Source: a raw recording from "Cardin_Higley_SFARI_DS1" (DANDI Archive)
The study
MeCP2 regulates gene expression; its loss causes Rett syndrome and its excess MECP2 duplication syndrome. The collection compares large-scale neocortical activity in awake, head-fixed control, MeCP2 knock-down and MeCP2 overexpression mice.

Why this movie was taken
It is one of many recordings, not chosen for what it shows. Mouse 03, a male, is in the CRISPR MeCP2 overexpression group; no stimulus is listed. Dorsal neocortex, both hemispheres, is seen from above by widefield imaging of GCaMP (brighter with pooled neural activity; each pixel pools many cells), corrected by the authors for blood-flow effects. Left: fluorescence, fixed contrast. Right: dF/F against each pixel's clip mean, smoothed, black -2.4% to white +4.4%, so mid-dark grey means no change. Midline and rear-vein changes are likely residual blood signal; mottling is noise. 200 frames cover 0 to 59.7 s, each averaging 3 raw frames taken at 10 Hz (0.3 s per frame). Only every 4th image line was used, then interpolated, so fine detail is lost. No motion or bleaching correction was added. Spatial scale is not recorded; the view may be rotated or mirrored. Wheel speed is 0 to 1 cm/s and face movement 5 to 25 on a 0 to 100 session scale (2 s means).

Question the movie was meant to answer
Does cortical fluorescence change over this minute, and if so where, when, how similarly in the two hemispheres, and with any relation to the recorded behaviour?

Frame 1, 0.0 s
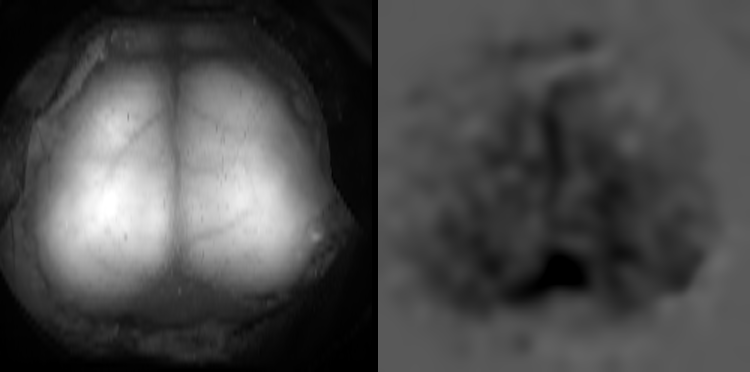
The two cerebral hemispheres of an awake, head-fixed mouse lie side by side, with sensory, motor and association areas spread over their dorsal surface. When neurons fire, calcium enters through voltage-gated channels and, at synapses, NMDA receptors. GCaMP binds it and brightens, so each pixel pools calcium in many cell bodies, dendrites and axons, smoothed over a few tenths of a second or more by the sensor's kinetics. In other mouse recordings, callosal connections and shared thalamic and neuromodulatory input keep the hemispheres closely matched, and arousal or movement raises activity broadly. MeCP2 tunes the expression of many genes, so its excess could shift excitation, inhibition or coupling, but one animal without a control cannot show that. This minute probes spontaneous activity while the mouse barely runs and moves its face little.

At the start, both hemispheres sit slightly below their own clip average, with patchy dips and no focal activation, so the cortex is probably in a relatively low-activity moment. The uneven resting fluorescence mostly reflects GCaMP expression, illumination and optics rather than activity. The deepest dip lies at the rear midline, over large veins, and another follows the midline sinus; both are better explained by residual blood absorption than by silenced neurons.

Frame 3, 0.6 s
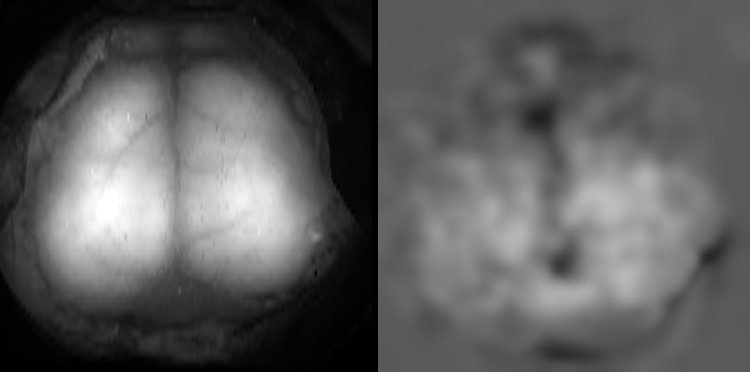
Neurons across the rear and middle cortex of both hemispheres probably became active together. Fluorescence there stayed below the clip mean through 0.3 s, then rose within one 0.3 s step to roughly 1 to 2% above it, somewhat more in one hemisphere, while frontal cortex stayed near its mean. The bright territory probably includes visual, retrosplenial and posterior somatosensory areas. It lights up without a resolvable starting point, so shared thalamic or neuromodulatory drive, with callosal coupling, fits better than slow spread from one focus, although a fast wave could be missed. The hemispheres match broadly but not patch for patch.

A brief movement or arousal shift could be the trigger, but the 2 s behaviour averages cannot show one this short. A thin dark line along one lateral margin could come from a tiny shift at that steep brightness edge; the measured displacement is far too small to produce a 1 to 2% rise inside the cortex. The shrinking rear-midline dip and the brightening just behind it are more likely vascular or edge effects than neuronal.

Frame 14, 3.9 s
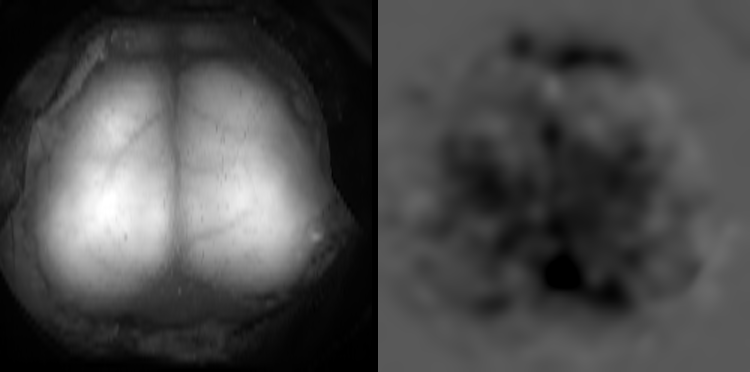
The cortex appears to swing between higher and lower pooled activity, with both hemispheres moving closely together. The first rise grew until 0.9 s, when middle and posterior cortex stood about 2.5 to 3.5% high and frontal cortex about 1%, so motor areas joined late and weakly. It had more than halved by 1.2 s, and by 1.8 s much of the cortex was about 1% below its mean. A weaker, more even rise lasted from 2.4 to 3.0 s, then fluorescence fell again. Now the medial and middle cortex of both hemispheres, probably somatosensory and adjoining motor or association areas, sits roughly 1.5% low, while frontal and lateral areas stay within about 1% of their mean.

Shared excitatory drive that waxes and wanes could produce this. The first burst lost half its height in about 0.4 s, which calcium clearance and GCaMP unbinding can match: driven mouse visual cortex cells show average GCaMP6 half-decays of 0.14 to 0.51 s (PMC4177405). Residual blood signal, including heartbeat aliased by 10 Hz sampling, remains possible. The deepening rear-midline dip is probably vascular and may contaminate neighbouring cortex.

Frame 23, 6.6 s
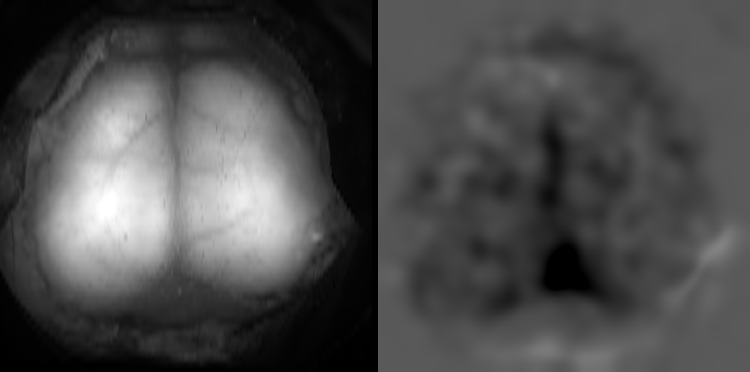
Frontal cortex, probably motor areas, now swings with a timing of its own. The low patch over middle cortex eased by 4.8 s, and by 5.4 s the frontal part of both hemispheres had dropped about 1% or more below its mean, more deeply on one side. Between 5.7 and 6.0 s it rose to slightly above its mean on both sides, while medial and posterior cortex stayed low; by 6.6 s the rise had largely gone. At 0.6 s the rear brightened and the front did not, so a single cortex-wide drive no longer explains all the swings. Regionally weighted thalamic or neuromodulatory input, shared across the midline through callosal axons, could. The change is small and brief, so residual blood signal remains possible.

The rear-midline dip shrank by 4.8 s, then grew again, and the sinus darkened along its length, probably as blood volume rose in these veins. A bright line along one lateral margin at 6.6 s suggests slight motion.

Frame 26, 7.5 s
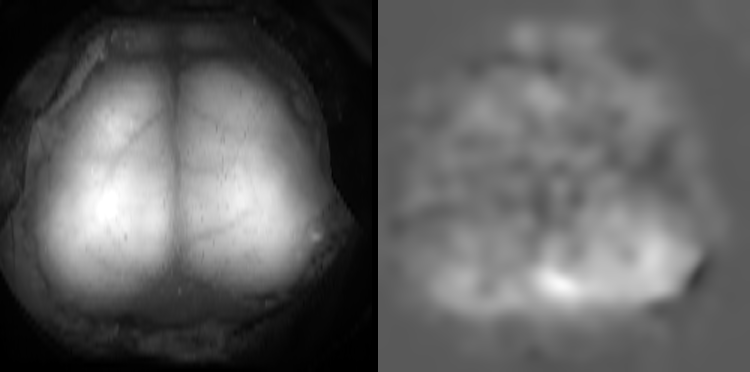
Neurons across posterior and middle cortex of both hemispheres probably fired together in a brief burst, larger than the first one. Between 6.6 and 6.9 s, fluorescence there jumped from slightly below the clip mean to beyond the +4.4% display limit in places, while frontal and lateral cortex rose by about 1 to 2.5%. It then fell more slowly: middle cortex dimmed first, and by 7.5 s the main excess remained in posterior cortex, probably including visual areas, and was stronger in one hemisphere. A fast rise and slower decay fit synchronous calcium entry followed by clearance and GCaMP unbinding; the uneven decay suggests activity lasted longer in that hemisphere's posterior areas.

The recurring territory supports shared, posteriorly weighted drive. The simultaneous rear-midline reversal from dark to bright suggests that blood signal contributes near the midline, so the true medial amplitude is uncertain; brain displacement is too small to explain a rise of this size. Wheel and face movement were low over these 2 s, although the averages cannot exclude a brief twitch as trigger.

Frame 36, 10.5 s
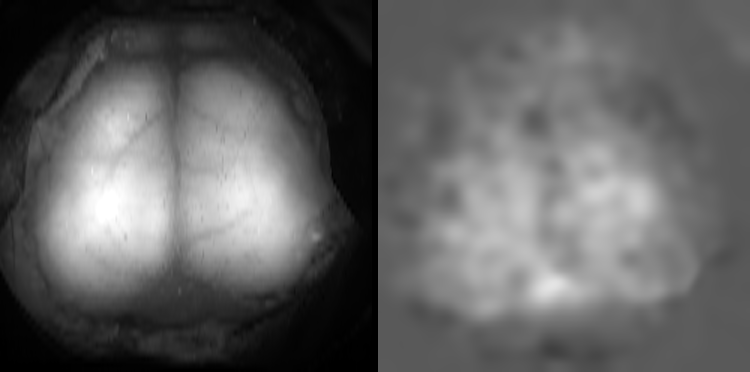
Frontal cortex became active on its own after the burst, before middle and posterior cortex fired together again. Middle cortex of both hemispheres slipped to or slightly below its mean by 8.1 s, while the one-sided posterior excess faded slowly, staying near 0.5 to 1% until about 9.0 s. At 8.7 s frontal and anterolateral cortex, probably including motor areas, rose to about 1 to 2% on both sides, more in one hemisphere, with middle cortex flat. This is the clearest regional separation so far and suggests drive reaching motor areas separately. By 9.9 s most of the cortex was low, deepest posteriorly in one hemisphere. Fluorescence then jumped by 10.5 s to roughly 2% above the mean across middle and posterior cortex on both sides, with about 1% frontally.

This third posterior-weighted rise strengthens the case for recurring shared drive, at irregular intervals. The lows could reflect synaptic depression, inhibition or withdrawn input, but a delayed blood response to the burst could also contribute. The sinus and rear midline stayed bright while neighbouring cortex fell at 8.1 to 8.4 s, so their signal is probably vascular, not neuronal.

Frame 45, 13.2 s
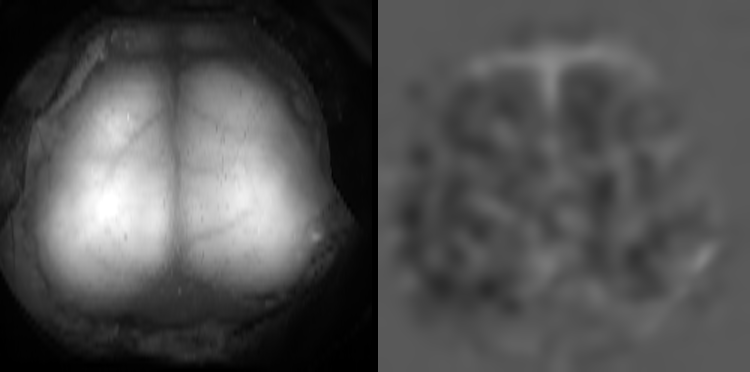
Neurons in middle cortex of both hemispheres probably became the main contributors as the rise continued. By 10.8 s two roughly mirror-image patches, probably in somatosensory or adjoining parietal cortex, reached 3% or more above the mean, while most of posterior cortex stayed at about 1 to 2%. The rise was sustained: this territory still stood near 2% at 11.4 to 11.7 s and 1% at 12.0 s, and took about 1.3 s to lose half its height, against roughly half a second after 6.9 s. Firing therefore probably continued. Face movement was the highest of the minute from 10 to 12 s and the wheel moved slightly, so these patches may reflect a small body movement and its sensory feedback. Brief spontaneous whisking in mice can accompany whole-body twitches that nudge the wheel (PMC13326863).

Middle cortex then reached its mean by 12.6 s, before posterior areas, and most of the cortex was about 0.5% low by 13.2 s. Local inhibition, synaptic depression or a delayed blood-volume increase could cause this. The rear midline peaked at 11.4 s while cortex dimmed, and the anterior sinus and front border are bright now, so both are probably vascular.

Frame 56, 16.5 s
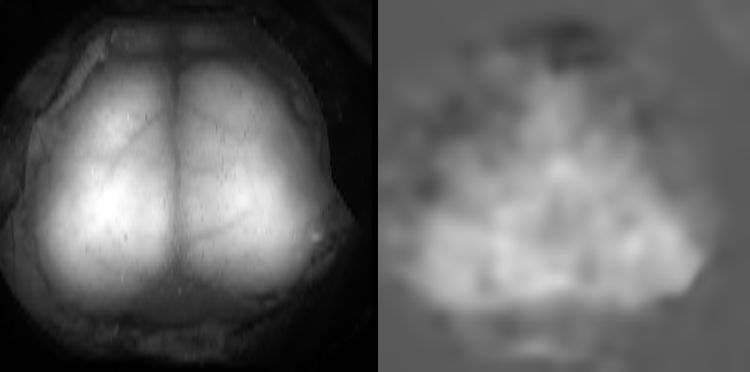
Neurons across posterior and medial cortex of both hemispheres probably became active together again, the fourth rise with this posterior weighting. Middle and posterior cortex first sank further, reaching about 1 to 1.7% below the mean at 14.1 to 14.4 s, then recovered by 15.0 s. A second, shallower low at 15.9 s was deepest in middle and medial cortex. By 16.5 s fluorescence had jumped to roughly 2 to 3% above the mean across probable visual and retrosplenial areas of both hemispheres. A weaker extension ran forward beside the midline, perhaps in cingulate or medial motor cortex, while lateral frontal cortex stayed near or below its mean.

The broad bilateral onset again suggests shared drive. The 15.9 s low had no clear preceding rise, so post-burst depression or a delayed blood response cannot easily explain every low; brief withdrawal of shared input, as in synchronized quiet-wake cortex, might. Because the rear midline also switched from very dark to bright and the anterior sinus lost its bright outline, blood signal may inflate the medial part. Wheel speed was zero and face movement low, so no recorded movement accompanied this rise.

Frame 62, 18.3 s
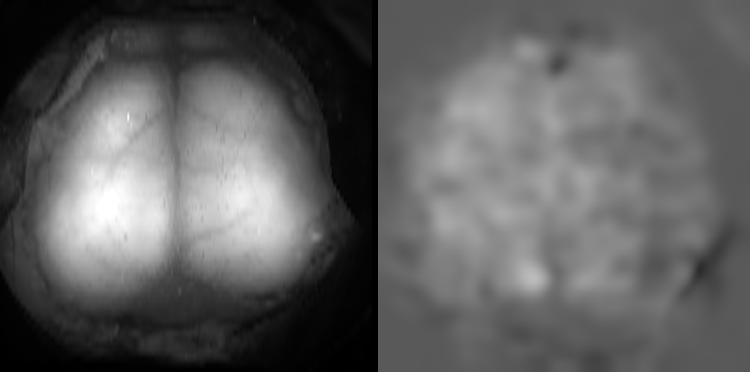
Neurons across nearly the whole dorsal cortex probably became active together after the deepest low so far. The fourth rise collapsed to near the clip mean by 16.8 s, and most of the cortex was about 1 to 1.5% low by 17.1 s. Middle and posterior cortex then sank to about 2% below the mean in both hemispheres at 17.4 to 17.7 s, while frontal cortex, probably motor, recovered toward its mean. Between 18.0 and 18.3 s fluorescence jumped to roughly 1 to 2% above the mean, this time frontally too and slightly more in one hemisphere.

Shared drive therefore is not always posteriorly weighted. Withdrawn excitation followed by its synchronized return could explain the swing, with frontal circuits released from the low earlier. Middle cortex lost half its height above its usual floor in about 0.3 s, which brief firing followed by calcium clearance and GCaMP unbinding can allow, given the 0.14 to 0.51 s half-decays reported for GCaMP6 (PMC4177405). The rear midline darkened with the collapse, so blood signal may have deepened the low. The dark posterolateral edge at 18.3 s marks at most a minute displacement, too small to create this broad rise.

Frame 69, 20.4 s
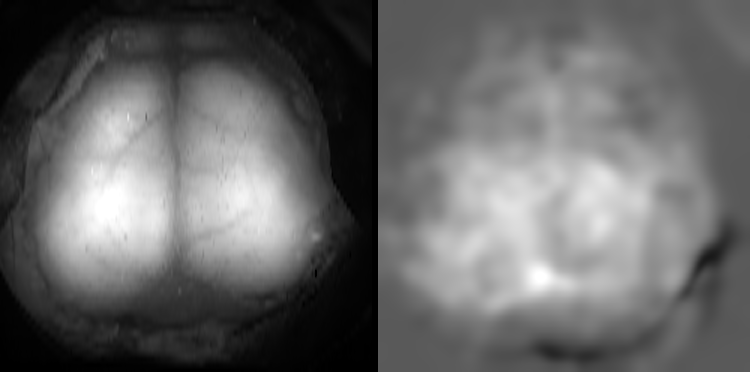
Neurons across middle and posterior cortex of both hemispheres probably fired together again, after another cortex-wide lull. The previous rise held until 18.6 s, then fell to near the clip mean by 18.9 s. It outlasted the 16.5 s rise by one step but then dropped just as steeply, so firing probably lasted longer rather than calcium clearing more slowly. Most of the cortex sank to about 1 to 1.5% low at 19.5 to 19.8 s and had partly recovered by 20.1 s. Within the next 0.3 s, middle and retrosplenial areas jumped to roughly 3% above the mean and probable visual areas to about 2 to 2.5%, while frontal cortex rose to only about 1%, so the posterior weighting has returned.

The last three rises are about 2 s apart, perhaps from slowly recurring shared drive. The rear and posterolateral margins turned dark with this jump, but the measured displacement is too small to account for more than a tiny part of it inside the cortex. Blood signal, especially at the rear midline, may still inflate the medial part.

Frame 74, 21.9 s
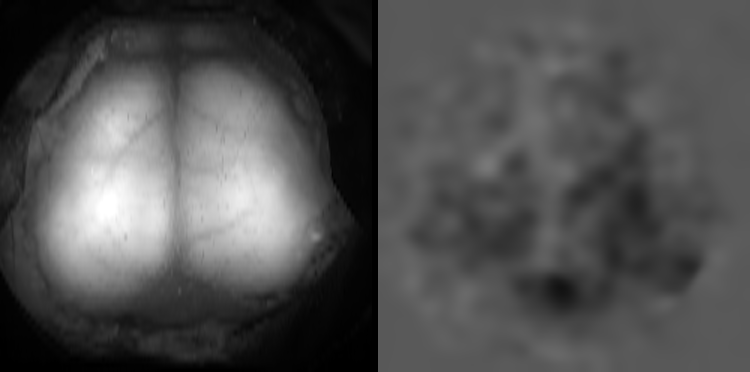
Neurons in probable somatosensory or parietal cortex of both hemispheres became the strongest contributors before activity subsided. At 20.7 s two roughly mirror-image patches there reached 3% or more above the mean, resembling the pair at 10.8 s, so this matched territory probably receives recurring shared input. Face movement averaged its second highest value so far from 20 to 22 s and the wheel moved slightly, as from 10 to 12 s, so a small body movement and its sensory feedback may accompany this pattern. By 21.0 s lateral frontal areas had slipped below their mean, while posterior cortex of one hemisphere stayed about 2% high. This remnant, probably in visual areas, outlasted most of its counterpart at 21.3 s. After the 6.9 s burst the opposite hemisphere held on longer, so neither side consistently leads.

Fluorescence neared the mean by 21.6 s and was about 0.5 to 1% low across middle and posterior cortex by 21.9 s. This decline over more than a second suggests firing that tapered off, followed by calcium clearance. The rear midline meanwhile alternated between bright and dark without matching swings in nearby cortex, so vascular signal does not readily explain the broader decay, though it may contribute to the final dip.

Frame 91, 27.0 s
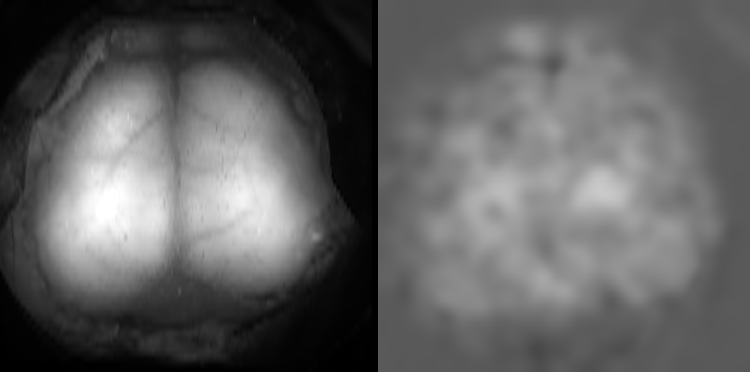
Neurons across nearly the whole dorsal cortex probably fell quiet together, then became active in two unequal rises. By 22.8 s both hemispheres were about 2% or more below their mean, frontal areas included, making this a broader low than the one at 17.4 to 17.7 s. By 23.7 s middle and medial cortex had rebounded to about 1% high, but the rise faded, and much of the cortex was again about 1% low at 25.2 to 26.1 s. Fluorescence now stands about 1.5 to 2% high almost everywhere, frontal cortex included. A probable parietal or somatosensory patch reaches about 3% in one hemisphere, with a weaker, more diffuse counterpart opposite.

Withdrawal and return of shared excitatory drive could explain this, with local circuits amplifying it unequally in that recurring territory. The longer gaps weaken the suggested 2 s rhythm. Blood signal may have deepened the 22.8 s low, but at 24.6 s the rear midline darkened strongly while most cortex stayed near its mean, so that dip is probably vascular.

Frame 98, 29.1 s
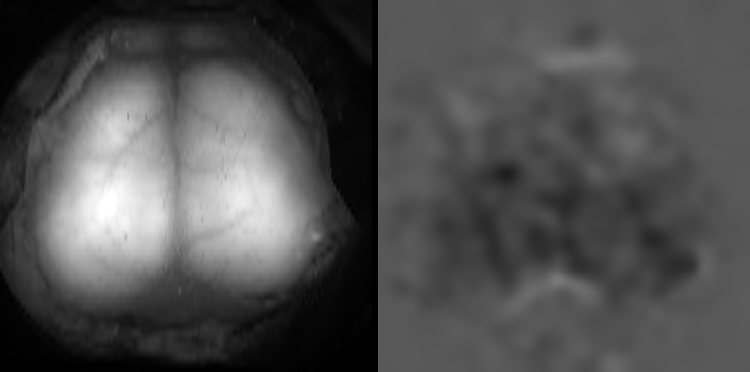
Neurons across middle and posterior cortex probably fell quiet, fired together briefly, then quieted again. The 27.0 s rise shrank within 0.3 s, lingering longest in the probable parietal or somatosensory patch of one hemisphere, where local firing may have outlasted the shared drive. Much of the cortex was about 0.5 to 1% low by 27.6 to 27.9 s. At 28.2 s the low was uneven, easing first posteriorly and medially. By 28.5 s middle and posterior areas of both hemispheres had jumped to roughly 1.5 to 2% high, with lateral frontal cortex near its mean, so the posterior weighting recurs.

This rise had largely gone by 28.8 s, and middle and posterior cortex is now about 1% low. Its height above the usual floor halved in about 0.4 s, a fall that calcium clearance and GCaMP unbinding can produce after brief firing. The rear midline flared with the jump, so blood signal may have inflated its medial part, while displacement at the posterolateral edge was too slight to matter inside the cortex. The thin bright rear and front borders now are more likely vascular or edge effects than neuronal.

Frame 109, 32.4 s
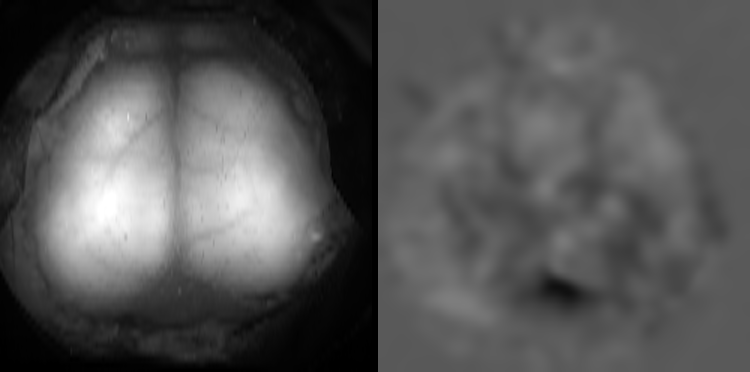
Neurons across middle and posterior cortex of both hemispheres fired together after a lull, then activity narrowed to the probable somatosensory or parietal territory. By 29.7 s most of the cortex was about 1% low. At 30.3 s medial, middle and posterior cortex remained low, while anterolateral cortex, probably including motor areas, rose slightly above its mean on both sides. At 30.9 s a burst reached about 3% in middle and medial cortex, 2% posteriorly and 1.5% frontally. By 31.2 s two roughly mirror-image patches stood out at about 3%, and this territory was still 1.5% high at 31.8 s. This repeats the sustained 10.8 and 20.7 s pattern, and again the wheel moved slightly and face movement was above its average from 30 to 32 s. A small body movement with sensory feedback to both hemispheres could explain the pairing, as could shared thalamic or callosal drive.

By 31.8 s bright bands converged on a flaring rear midline. One follows a visible surface vein, so this pattern is probably vascular. Now middle and posterior cortex lies near its mean, with frontal cortex slightly high, while the rear midline has turned dark without a matching neuronal swing.

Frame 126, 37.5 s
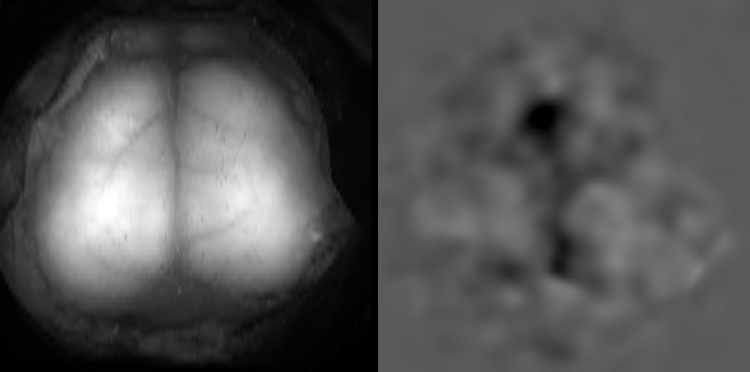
Neurons across most of the dorsal cortex probably fell quiet together twice, the first time very deeply. Fluorescence slid through 33.0 to 33.6 s and at 33.9 s middle, medial and posterior cortex stood about 1.5 to 2% or more below the mean in both hemispheres, second only to the 22.8 s low, while anterolateral cortex was only 0.5 to 1% low. Within 0.3 s most areas were back near their mean, and at 34.5 s a mirror-image middle territory was about 1% high. The cortex sank again by 35.4 to 35.7 s, to about 1.5 to 2% in middle cortex.

By 36.3 to 36.9 s anterolateral cortex, probably including motor areas, was about 0.5% or slightly more above its mean on both sides while middle and medial cortex stayed about 1% low. By 37.5 s middle cortex is slightly high and frontal cortex near its mean. Motor areas thus swing partly on their own, though stepwise spread of recovery is not resolved.

A slow slide ended by an abrupt return fits withdrawal and synchronized return of excitatory drive. The first low followed the movement-period rise by about 3 s, so a delayed blood response could deepen it. The sinus and rear midline were very dark then, and the compact dark spot over the anterior midline is probably vascular.

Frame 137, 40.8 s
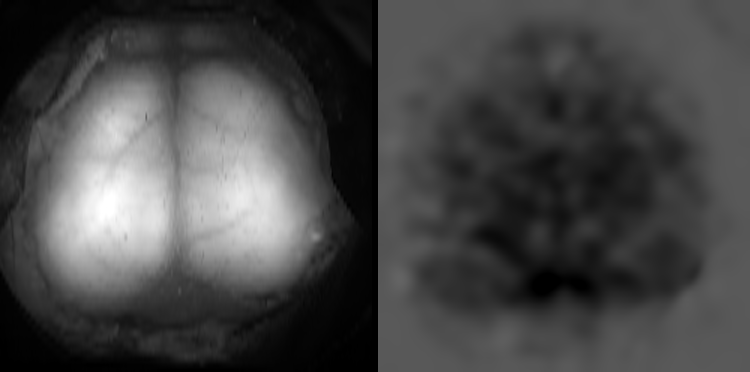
Neurons across middle and posterior cortex of both hemispheres fired together in one of the largest bursts of the minute, then nearly the whole dorsal cortex probably fell quiet. Between 37.5 and 37.8 s fluorescence jumped from about its mean to nearly 4% high in middle and medial cortex, about 3 to 3.5% posteriorly and 2% frontally. By 38.1 s it had roughly halved, leaving weaker mirror-image patches of about 2 to 2.5% in the probable somatosensory or parietal territory, which persisted to 38.4 s. A brief broad discharge followed by a lingering middle focus suggests shared drive that ends quickly while this matched territory keeps firing a little longer. Face movement was low and the wheel still from 36 to 38 s, so no recorded movement accompanied the burst.

The patches had faded by 38.7 s. After a shallow low at 39.3 s and a near-mean pause at 39.6 to 39.9 s, middle and posterior cortex sank, slightly more in one hemisphere at 40.2 s, and by 40.8 s both hemispheres are about 1 to 1.5% low, frontal areas included. Withdrawal of shared excitation fits this breadth better than local depression where the burst was strongest. Delayed blood-volume increase could still deepen the low, and the very dark rear midline is probably vascular.

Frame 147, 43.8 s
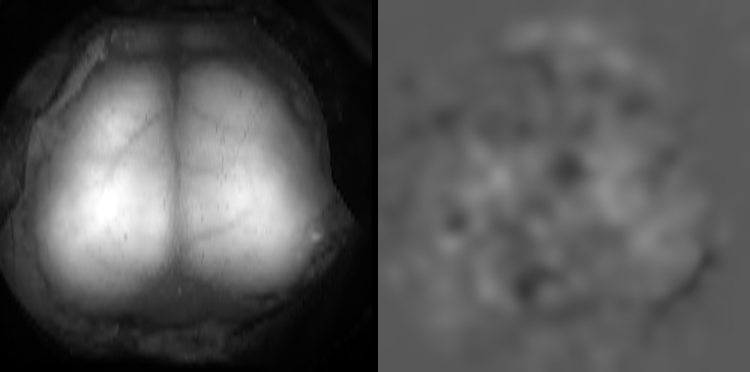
Neurons across middle and posterior cortex of both hemispheres probably fired together again, after an uneven recovery from the 40.8 s low. Lateral and posterior areas returned to about their mean by 41.7 s while medial and middle cortex stayed about 0.7 to 1% low, so shared excitation may return to lateral circuits first, though blood signal near the midline could exaggerate the difference. Much of the cortex sank again by 42.9 s, deepest medially, then jumped within 0.3 s to about 3% high, with a weaker frontal rise of about 1%. Middle cortex of one hemisphere held its peak to 43.5 s while the other had begun to fall. By 43.8 s most areas are near their mean, with about 1% remaining in the probable somatosensory or parietal territory of both hemispheres.

This supports recurring, posteriorly weighted drive. The midline sinus turned very dark along its length just before the jump, and the rear midline then flared, as vascular signal would, so the medial size is doubtful. The posterolateral edge flipped from bright to dark, but the measured displacement is too small to explain the rise across both hemispheres, and the behaviour averages show no clear movement.

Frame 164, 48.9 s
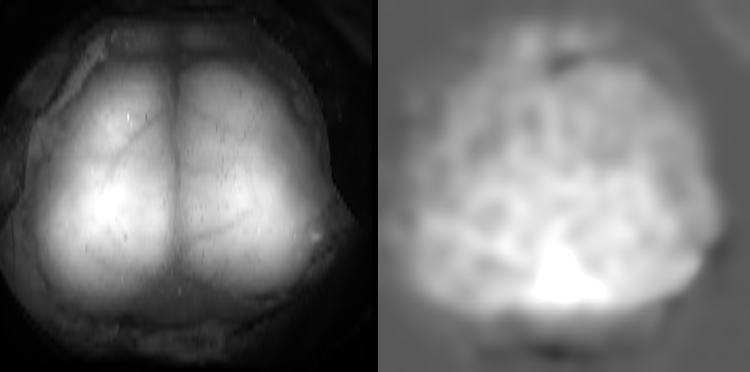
Neurons across nearly the whole dorsal cortex fired together after several smaller swings. Most of the cortex was about 0.5 to 1% low by 44.7 s, then at 45.0 to 45.3 s middle and medial cortex rose to about 1 to 2%, slightly more in one hemisphere, with frontal areas up to 1% high. This weaker rise had ended by 45.6 s, and much of the cortex sank to about 1% low at 46.2 to 47.1 s, deepest in middle and medial areas. Fluorescence reached its mean at 47.7 s, when shared excitation seemed to be returning, but dipped to about 1% low again at 48.3 s. By 48.9 s middle and posterior areas of both hemispheres stand about 3 to 3.5% high and frontal areas about 2%, one of the broadest and strongest rises so far.

A strong return of shared thalamic or neuromodulatory drive, spread by callosal and other cortical connections, fits this breadth. Wheel speed was zero and face movement low over these 2 s, so no recorded movement accompanies it, although a twitch could be averaged away. The rear midline brightened one step earlier and now exceeds the display limit, so blood signal probably inflates the medial posterior part.

